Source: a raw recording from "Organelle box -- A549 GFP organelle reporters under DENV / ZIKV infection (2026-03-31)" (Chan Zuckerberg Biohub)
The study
Live A549 human lung adenocarcinoma cells, each well carrying one GFP-tagged organelle marker, were imaged in 3D every 6 h on a spinning-disk confocal. The conditions were Dengue virus infection, Zika virus infection and two uninfected replicate wells. The collection lets organelles be compared between infected and uninfected cells over time.

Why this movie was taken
It is one uninfected control field (well A1) out of 18 control fields with this marker; it was not chosen for what it shows. Two grey panels show the same field. Left: GFP-tagged SEC61B, a marker for endoplasmic reticulum, as the archive's maximum projection, which may not span the cells' whole depth. Right: label-free phase, a single plane, reconstructed from brightfield. Scale 0.352 µm per pixel, so each panel is about 210 µm wide. There are only 4 frames, at 0, 6, 12 and 18 h after the first, so cells can move, divide or detach unseen between frames. No virus was added to this well. Fluorescence is shown with gamma 0.7 and fixed contrast; the brightest parts can saturate. Bleaching, drift and focus are uncorrected. The virtual-stain channels (nucleus, membrane) are not shown.

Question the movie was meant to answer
Without infection, what do the cells and their SEC61B-GFP signal look like over 18 h, and what, if anything, changes, as a baseline for the infected wells?

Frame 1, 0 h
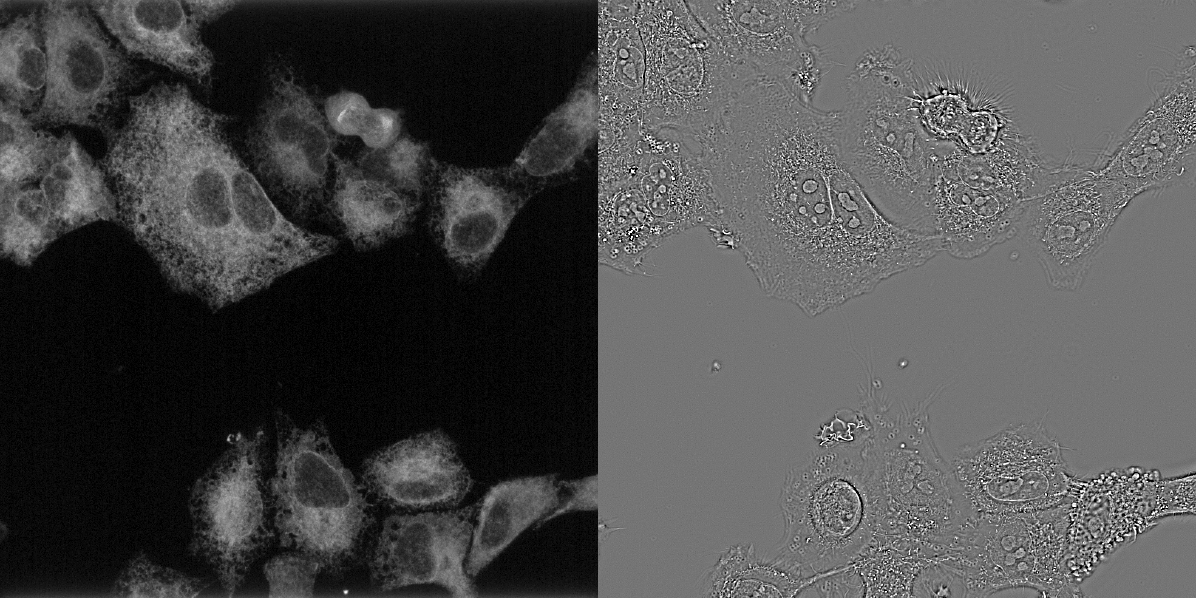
The endoplasmic reticulum of these A549 lung cancer cells is one continuous membrane system: nuclear envelope, sheets and branching tubules. SEC61B is a small tail-anchored subunit of the Sec61 channel, through which new secretory and membrane proteins enter the ER, so the GFP tag maps ER membrane rather than measuring translocation. Dengue and Zika viruses translate their proteins at this membrane and fold it into replication sites, so this virus-free well asks how much the ER changes through growth, migration and division alone.

The cells are subconfluent, in islands around open substrate, and their ER looks ordinary: dense around the nuclei, thinning to a lacy network at the edges, with a SEC61B rim marking the nuclear envelope and the nuclear interior dim. The broadly spread cell in the upper island probably holds two nuclei: phase shows a line between them, but SEC61B is brightest there, as expected where two nuclear envelopes touch, and not dark as at borders between neighbours. Beside it, a rounded pair joined at a waist is probably in late division; retraction fibres still tie it to the substrate. Its SEC61B is about twice as bright as in typical flat cells, through thickness, expression or both, with the most intense ER in a bar toward the outer side of each half. In the lower island, one cell is studded with small surface blebs yet keeps an intact nucleus and smooth ER, so blebbing belongs in the uninfected baseline too.

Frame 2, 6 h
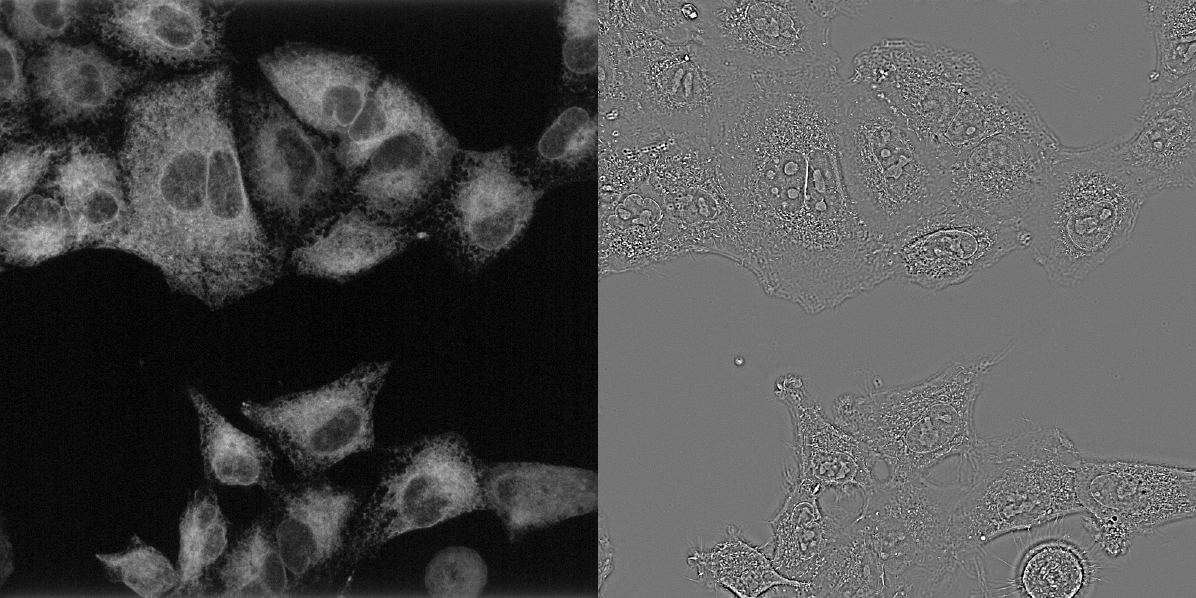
The cells kept dividing and migrating while their ER held its ordinary layout; about 26 cells are in view, up from about 22, though some may have crossed the field's edge. The rounded pair is gone; two close-set nuclei in flat, well-spread cytoplasm now lie near its old position, with a SEC61B-poor cleft beside the nuclei that suggests two cells. They are probably its daughters re-attached after division, though a 6 h gap prevents tracing them. Their SEC61B again forms nuclear rims and a peripheral network, as expected when ER re-extends along microtubules after mitosis. They are about as bright flat as the pair was round, so if they are its daughters, expression level explains much of its brightness.

Another cell, at the lower edge, has rounded up with short retraction fibres and shows no nuclear rim, so it is probably in mitosis with its envelope already merged into the ER. Its SEC61B is fairly even and only about half as bright as the earlier pair, so rounding alone does not set the signal.

The lower island has rearranged into more small, tapered cells, some reaching into open substrate with lacy ER filling their protrusions. Where the blebbed cell lay, a smooth-sided cell now has an intact nucleus, so that blebbing probably passed without death. The broad cell has pulled in one pointed side; its ER runs unbroken above and below the two nuclei, which favours one binucleate cell.

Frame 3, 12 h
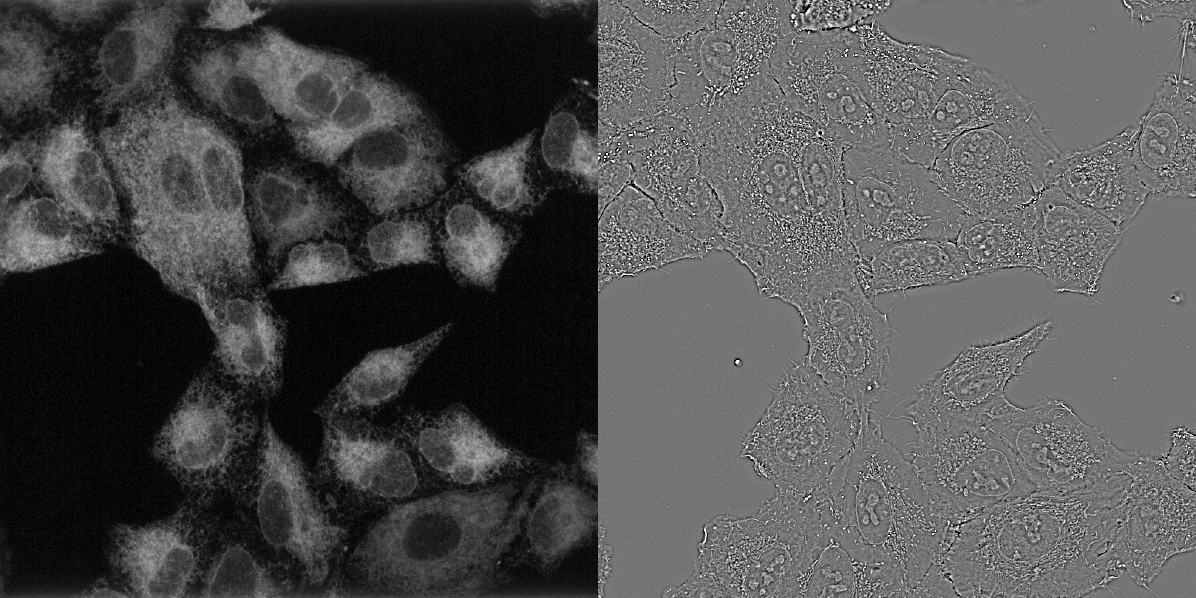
The cells have probably added to their number, to about 29 in view, and have closed part of the gap between islands, while their ER keeps the same architecture. Along the free edge of the upper island, four small cells now occupy the region held by two larger ones at 6 h, which suggests both divided unseen; SEC61B already forms nuclear rims, a dense juxtanuclear mass and a lacy edge in each. A small cell now bridges the islands beneath the broad cell, probably by migration.

The dim rounded cell is gone. Flat, evenly dim cells now lie nearby; they could be its progeny or its dim neighbour, spread and moved. Dimness in flat cells supports expression level as a source of brightness differences. At the top edge another cell is contracted and blebbed, mostly outside the field, so its stage or fate cannot be read.

The line inside the broad cell remains where its two nuclei touch, less sharp because phase is now focused closer to the substrate. SEC61B still peaks along it and the ER runs unbroken beyond it, again favouring one binucleate cell. Several nuclei are indented or lobed, as some were earlier, so irregular nuclear shapes also belong in the uninfected baseline.

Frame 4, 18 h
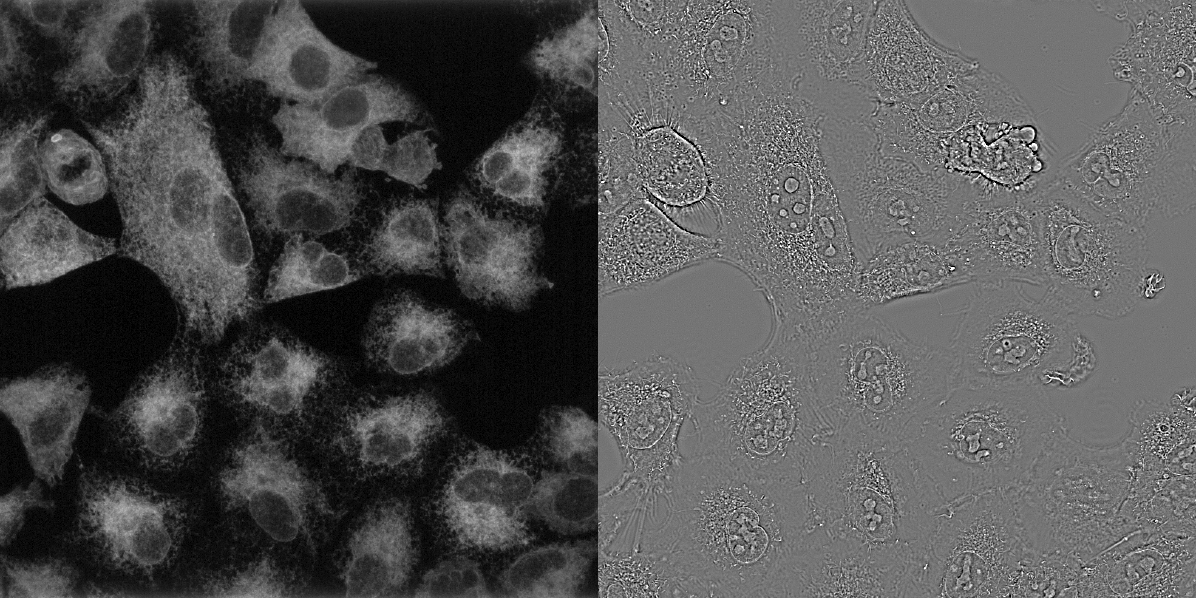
Without virus, the cells keep cycling and spreading; about 33 are now in view, and ER-positive area has risen from about 46% to 52% of the field. Beside the broad cell, a neighbour has rounded up on retraction fibres. Its SEC61B surrounds a dark central bar with no nuclear rim, fitting metaphase: the envelope has been absorbed into the ER, as in other vertebrate cells (PMC3501164), and the chromosome plate excludes ER membrane. A small bright SEC61B ring near one end may be a local ER whorl or wrapped body.

In the upper island, a contracted cell has two lobes joined at a waist, with large blebs mostly on its outer end and dim, mottled SEC61B without nuclear rims. This is probably late division: waisted, polar-blebbed pairs with dim SEC61B also occur in other uninfected fields, and flat cells occupy their places 6 h later. Apoptosis is not excluded. Irregular ER-poor fragments lie more than 70 µm away at other cells' edges; similar ones were present at 0 h, so they are not evidence that this cell died.

Lower-island cells have lost their tapered shapes and spread, their ER dense around often lobed nuclei and lacy in thin margins, narrowing the gap between islands. The broad cell has elongated toward them, its two nuclei now offset within ER that shows no clear border, again favouring one binucleate cell.

Across 18 h, ER form follows cell shape and division, with no field-wide reorganisation; infected wells must be judged against this variation.

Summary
The ER of these A549 cells is a continuous membrane system, and SEC61B-GFP marks its nuclear envelope, dense perinuclear region and peripheral network. Over 18 h, the cells in view rose from about 22 to about 33, by division and probably some entry from outside, ER-positive area grew from about 35% to 52% of the field, and the gap between two islands narrowed, while the ER kept its layout and followed cell shape. At 0 h, a rounded pair was probably finishing division. By 6 h, two flat cells with nuclear rims and lacy margins lay near its place, probably its daughters, and another cell, without a nuclear rim, had rounded up at the lower edge. At 12 h, small cells along the upper island's free edge suggested divisions between frames, and one cell bridged the islands. By 18 h, lower-island cells had spread out with thin margins. One cell looked like metaphase, its ER surrounding a dark bar, and another was two-lobed and blebbed, probably in late division though death is not excluded. From other work, microtubules and ER-shaping proteins help keep the ER extended and rebuild it after mitosis; neither was imaged here.

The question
Largely, as a qualitative baseline. All four frames show uninfected cells with nuclear rims, diffuse perinuclear ER and lacy edges, without field-wide ER collapse or reorganisation. What changes is cell number, position, spreading and division state: rounded cells at 0, 6 and 18 h, a contracted cell at the edge at 12 h, and broad spreading at 18 h. No death is certain, and blebbing occurs without virus. Typical SEC61B brightness in cells stays nearly level, but it varies between neighbours in every frame, so a bright or dim cell alone would not indicate infection. Compact, very bright clumps of ER would be more telling: none appear here and at most three small ones in any frame of three other control fields, against about 22 at 18 h in one Zika field and 32 in one dengue field. This fits the perinuclear ER clusters in which flaviviruses replicate (PMC10754076), although no viral marker was imaged. One field cannot give division or death rates, 6 h gaps prevent reliable tracing, and uncorrected bleaching and focus limit intensity trends.

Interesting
1. The broad cell seems to keep two nuclei throughout. From 6 h its ER runs without a gap past the line where they touch, unlike the SEC61B-poor gaps between neighbours, so that line is probably the apposed nuclear envelopes. It may be binucleate after failed cytokinesis or fusion. I am fairly confident of the two nuclei, not of the origin. A membrane marker with DNA stain, and frequent imaging, would test it.

2. Many lower-island nuclei are lobed at 18 h, beside dense juxtanuclear ER; some are already lobed earlier and others appear in other control fields. Mitotic errors, imaging stress, tag expression or forces from spreading could cause this. The shapes are clear, but the cause is unknown. Lamin staining, chromosome-segregation movies, and comparison with untagged and unilluminated cells would separate these.

3. Lower-island cells go from tapered at 6 h to broadly spread at 18 h, with SEC61B concentrated around the nucleus. Thicker cell centres may explain much of this, so diffuse perinuclear ER need not mean infection, whereas the compact clumps in infected wells look distinct. I am fairly confident of the shape change, less of real ER redistribution. SEC61B could be compared with a cytosolic volume marker in full 3D stacks, in infected and control wells.

